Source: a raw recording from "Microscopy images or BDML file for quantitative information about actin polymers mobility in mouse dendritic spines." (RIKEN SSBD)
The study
The authors image cultured mouse hippocampal neurons before and after glutamate uncaging, a protocol for inducing structural long-term potentiation of dendritic spines, and ask how actin filaments affect the movement of large molecules inside spines.

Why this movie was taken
It is one short example series from a neuron with ADF and cofilin knocked down by shRNA; a control shRNA series is also archived. Grey is EGFP5, five EGFPs in tandem, a soluble cytoplasmic fill that shows the shape of the dendrite and spines. Six unevenly spaced two-photon frames, at -20, -10, -1, +1, +15 and +30 min; uncaging, inferred from the study design and time list, is at time 0, between frames 3 and 4. The target spine is not marked and pulse settings are unknown. Field 26.4 µm wide, 0.034 µm per pixel as shown (enlarged 3x). Frames appear to be maximum projections, so depth is lost and diffusion is not mapped. Light smoothing, fixed contrast, gamma 0.7, no bleach correction; black edge strips are probably drift-correction padding.

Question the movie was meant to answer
With ADF and cofilin knocked down, do the shape, size or brightness of spines differ before and after uncaging, and if so, which spines and when?

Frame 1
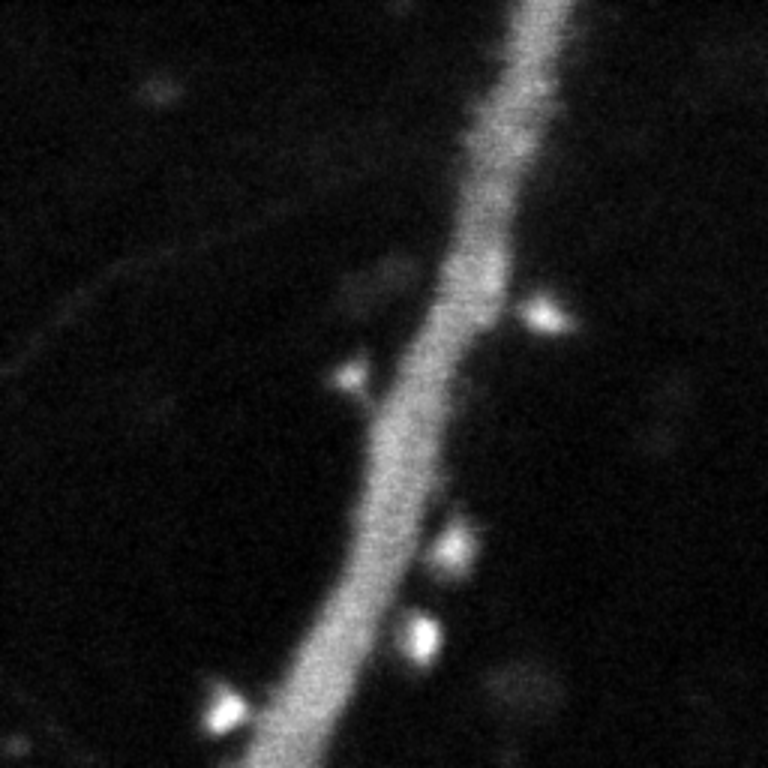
This hippocampal dendrite carries at least five spines, the small compartments where excitatory synapses usually sit, and it is at rest 20 minutes before stimulation. Each head normally holds a branched actin network that grows at its ends and is dismantled by ADF and cofilin, which sever filaments and recycle subunits. In other work, glutamate acting through NMDA receptors lets in calcium, actin is remodelled, cofilin accumulates in the spine, and the head enlarges within minutes, part of that growth persisting (PMC7688896). Here ADF and cofilin are knocked down, so filament turnover is probably slowed; the test is whether a spine can still expand and hold its gain.

EGFP5 fills shaft and heads, so the spines are presumably continuous with the dendrite, although most necks are too thin or dim to resolve; the small spine on the opposite side from the lower pair shows a faint one, and the bottom spine nearly abuts the shaft. The heads differ in size, and several are angular or pointed, as an uneven actin cortex might make them. The heads outshine the thicker shaft, which blur alone would not produce: organelles may displace the fill from the shaft, or the large EGFP5 may be retained in spines. Heads also outshine the shaft in the control-shRNA neuron, so this is not peculiar to the knockdown.

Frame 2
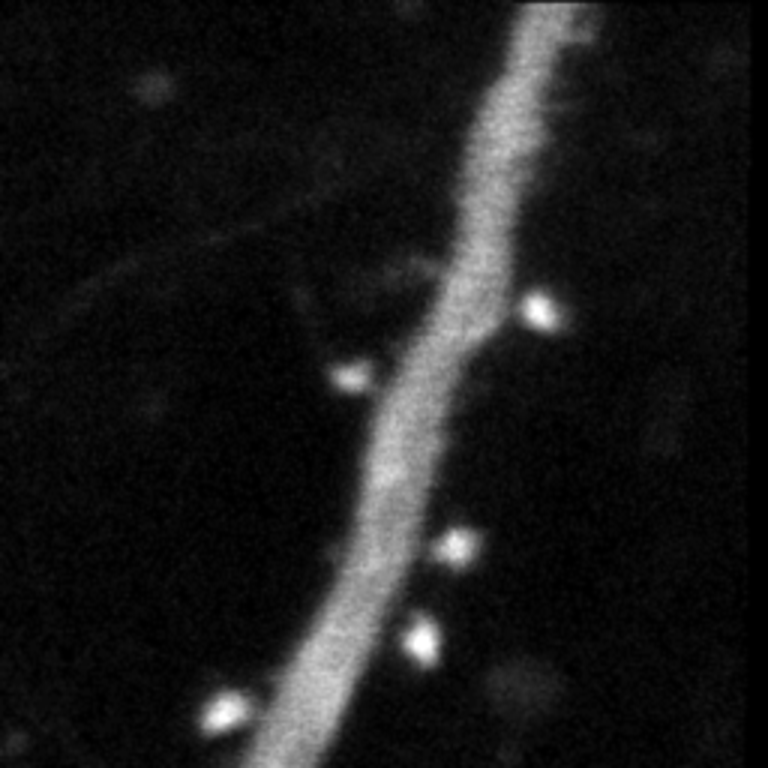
The resting spines keep their places but not their exact outlines, showing how much they vary before any stimulus. All five persist. The head on the outer side of the shaft's bend loses its pointed tip and looks rounder and slightly brighter, the upper head of the lower pair also rounds up, and the bottom spine loses its upward projection. The small spine opposite broadens, its total EGFP5 rising by about a sixth, and its head now lies closer to the shaft along a short, faint neck. The lower pair and the bottom spine instead lose about a tenth of their signal.

Such reshaping within ten minutes fits an actin cortex that still pushes and retracts locally, so the knockdown probably leaves some filament turnover, through residual ADF/cofilin or other factors. The shaft's edges are also smoother now, so steadier imaging could explain some lost points, although gains in some heads and losses in others argue against a single change of focus. The angular heads noted earlier were therefore not a stable feature.

A faint process now appears to meet the shaft above the small spine, and a stub shows near the top; both could be dim protrusions newly in focus rather than new growth. Any response to uncaging must exceed this baseline variation.

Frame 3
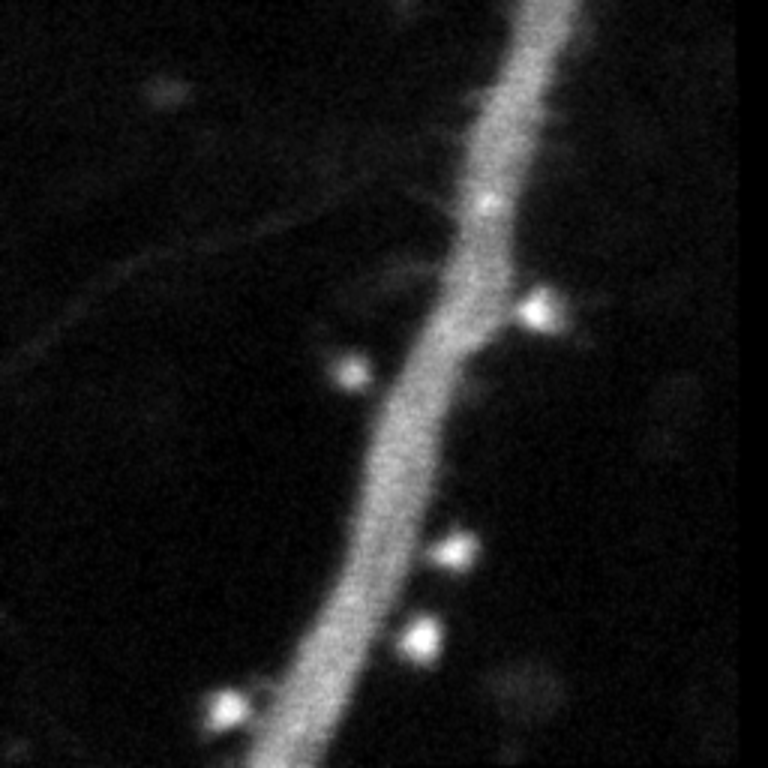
The spines are still unstimulated, because this third frame is the -1 min time point, and they keep remodelling at rest. All five persist, but they change in different directions: the head at the bend turns triangular and broader, its inner corner now reaching the shaft, while the lower head of the pair broadens slightly and loses its pointed outline. The upper head of the pair draws out toward the shaft, and the small spine opposite becomes rounder and slightly dimmer at its peak. The bottom spine shortens into a rounder head, and a faint, thin process arches between it and the shaft. A single focus shift would not easily explain such mixed changes, so local actin pushing and retraction probably continues despite the knockdown, although small tilts of individual heads could contribute.

A compact bright spot appears within the shaft above the bend, perhaps a spine lying over the shaft in projection or a local pool of EGFP5. The faint process above the small spine persists, but the stub near the top is no longer clear.

The bend spine's broadening precedes uncaging, so it cannot be counted as a response.

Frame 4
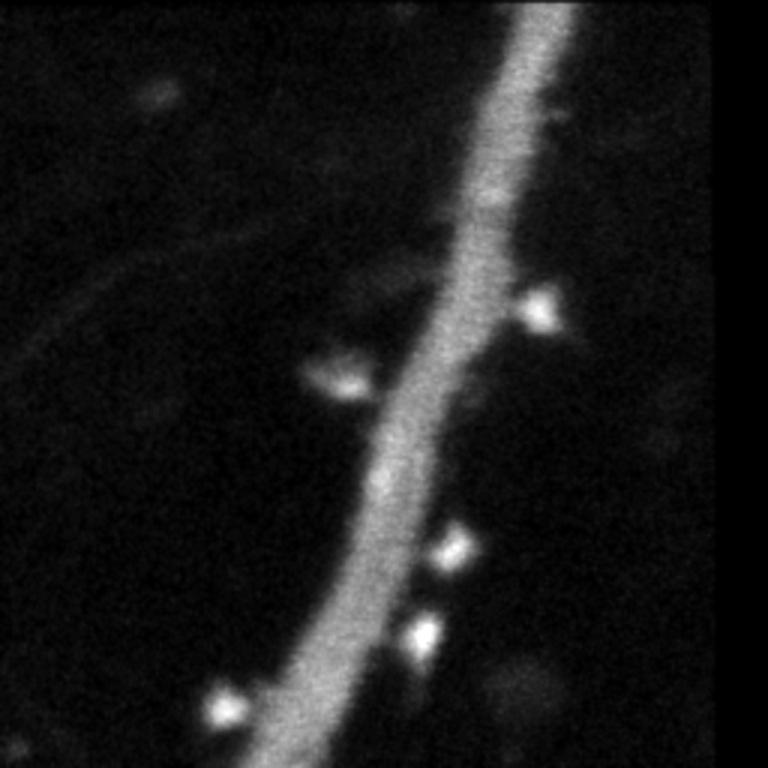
Two minutes on, and about one minute after the inferred uncaging (this fourth frame is +1 min, despite its label), one spine enlarges clearly. The small spine opposite the lower pair spreads away from the shaft to roughly one and a half times its former width, and its total EGFP5 rises to about 1.5-1.7 times its resting mean, so cytoplasm has probably entered the spine as well as spreading within it. A dim outer lobe appears beside a bright part that stays close to the dendrite; being dimmer than the head, the lobe is probably thin, perhaps pushed out by new actin polymerization.

Its speed and restriction to one spine make this the best candidate target. If so, the initial expansion survives the knockdown, though this spine also broadened at rest, and tilt or an overlapping process could contribute. At the same time point in the control-shRNA neuron, one spine also spreads into dim lobes beside a brighter part, with nearly three times its resting signal, so the lobed form is not peculiar to the knockdown.

The other four heads do not clearly enlarge. The lower head of the pair narrows and extends a faint tail and its upper neighbour becomes more angular, both within baseline remodelling. The bright spot in the shaft fades, so it was probably transient or focus-dependent.

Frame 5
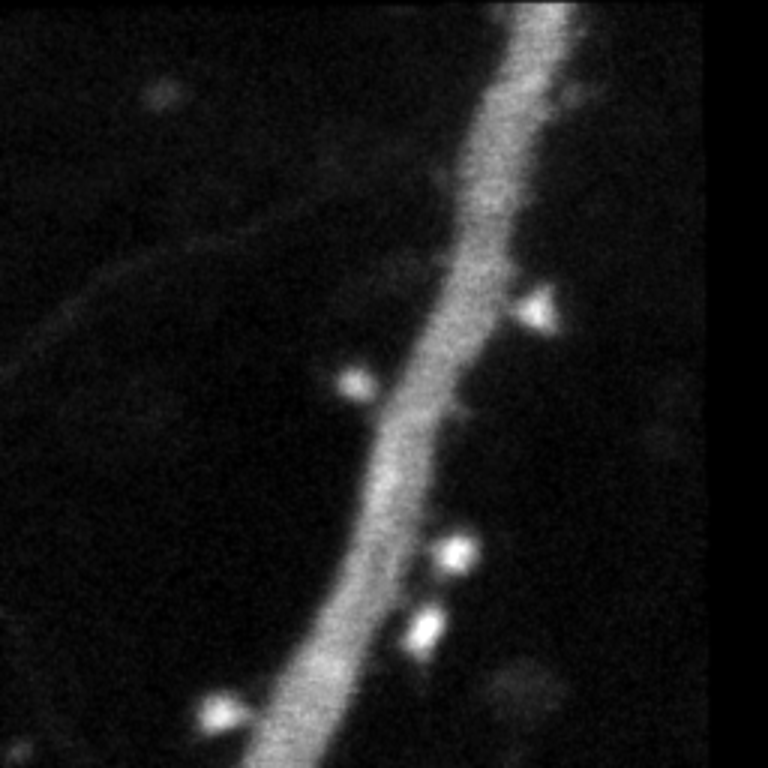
The small spine opposite the lower pair has lost its expansion by this fifth frame (+15 min, despite its label). The dim outer lobe is gone, leaving a compact head about two thirds as wide as at +1 min; its core is as bright as before, but its total EGFP5 has fallen by about a third, to within about 15% of its resting mean. If this is the stimulated spine, it could enlarge but not hold its gain. In the control-shRNA neuron, the spine that spread at +1 min has by now also lost its lobes, yet it is a rounded, larger head with roughly twice its resting signal. In other work, cofilin knockdown blocks long-term enlargement (PMC5011767), and cofilin accumulating in stimulated spines forms a stable complex with actin (PMC7688896); depleting ADF and cofilin may prevent that consolidation. However, the lobe could have been a spontaneous protrusion that collapsed, and the 14-minute gap hides when it retracted.

The other four spines persist without comparable loss, so general dimming or bleaching is unlikely to explain the change. The upper head of the pair rounds up and brightens modestly; its lower neighbour, bright and elongated parallel to the shaft, shifts about 0.3 µm closer to it. The bottom spine tapers toward the shaft. These changes resemble resting remodelling, and no other spine shows clear delayed enlargement.

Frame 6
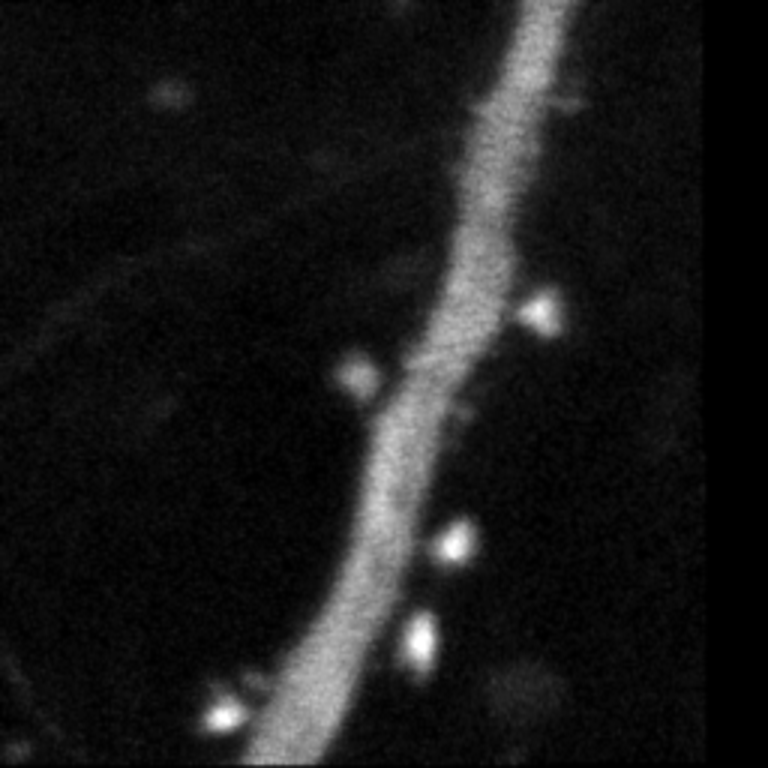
Half an hour after the inferred uncaging, no spine shows lasting enlargement. The small spine opposite the lower pair, the candidate target, stays compact, without its +1 min lobe. Its head is slightly broader and more angular than at +15 min but about a quarter dimmer at its core, so its total EGFP5 is nearly unchanged and close to the resting level, with no sign of renewed volume gain; a small shift in depth could spread the signal this way. The responding spine in the control-shRNA neuron still holds about 1.6-1.8 times its resting signal. If the small spine was the target, its growth was transient, as expected if ADF/cofilin loss impairs consolidation of new actin, but one unmarked spine from each condition cannot establish that cause.

The other four spines persist and keep remodelling. The lower pair's heads move about 0.7 µm apart, back to roughly their resting spacing, and the lower one keeps its elongated shape but turns away from its alignment with the shaft. The bottom spine's head becomes more compact, continuing a slow loss of signal that began before uncaging, now about a fifth below its resting mean. Faint projections lie beside it, perhaps thin actin-driven protrusions; a similar one was present at -1 min, so they need not be a response. Knockdown has therefore not frozen spine shape, though tilt could explain some of these changes.

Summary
Dendritic spines take their shape from branched actin, which grows at filament ends and is severed and recycled by ADF and cofilin. In other work, glutamate-driven calcium entry remodels this network, enlarging a stimulated spine within minutes, and cofilin helps stabilise the gain; its knockdown blocks long-term enlargement (PMC5011767). Here both proteins are depleted, and EGFP5 reports cytoplasmic shape.

Five spines persist throughout. Between -20 and -1 min they already remodel: heads round up, lose points or become angular, so residual or ADF/cofilin-independent actin turnover probably remains. At +1 min the small spine opposite the lower pair spreads into a bright part and a dim outer lobe, about one and a half times its former width and 1.5-1.7 times its resting EGFP5 signal. By +15 min the lobe is gone and the signal is within about 15% of rest; at +30 min the head is slightly broader but dimmer, its total nearly unchanged. The other four keep changing outline without sustained enlargement. In the control-shRNA neuron, one spine reaches nearly three times its resting signal at +1 min and keeps about twice at +15 and 1.6-1.8 times at +30 min. If the small spine was stimulated, its growth was rapid but smaller and transient, perhaps because new actin was not consolidated.

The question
Partly answered. The small spine opposite the lower pair shows the clearest difference after uncaging: it is broader, two-lobed and holds more EGFP5 at +1 min than at -20, -10 and -1 min, then is compact and close to its resting signal at +15 and +30 min. Its core is dimmer only at +30 min, where a depth shift may contribute. The other four spines change shape both before and after time 0, with no clear uncaging-linked change in size or brightness; the bend spine became triangular by -1 min, and the bottom spine loses signal slowly from the first frame. The control series shows a spine that keeps a gain, which points the expected way, but it is one example per condition. The movie cannot confirm which spine was stimulated, when the lobe retracted, or whether knockdown caused the collapse, because the targets are unmarked and the frames are sparse.

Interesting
1. The candidate spine grew as a dim lobe beside a bright part rather than swelling evenly, and so did the responding control spine, which then rounded into a larger head. Lobed spreading may therefore be the ordinary early form of growth, with the difference lying in whether it is consolidated. The shapes are clear, the mechanism uncertain. Imaging labelled actin with EGFP5 every few seconds, with mock uncaging in both conditions, would test this.

2. Thin stubs appear along the shaft: below the bend on its outer side at +15 and +30 min, nearer the top at +1, +15 and +30 min, and a separate one about 2.5 µm farther along at -10 min only. Faint haze at the first two places before uncaging suggests that some were present but out of focus. They may be filopodia or immature spines; the control dendrite has thin protrusions too, so nothing here ties them to altered actin turnover. Confidence is low to moderate. Counting them in faster z-stacks, with control and shRNA-resistant cofilin rescue, would help.

3. The bend spine is triangular at -1 min and stays angular through +30 min, while the upper head of the lower pair alternates between round and angular. Individual spines may differ in cortical actin stability or synaptic anchoring. Confidence is moderate for the shapes, low for the cause. Super-resolution actin and PSD-95 imaging, plus photobleaching of labelled actin, could distinguish these.

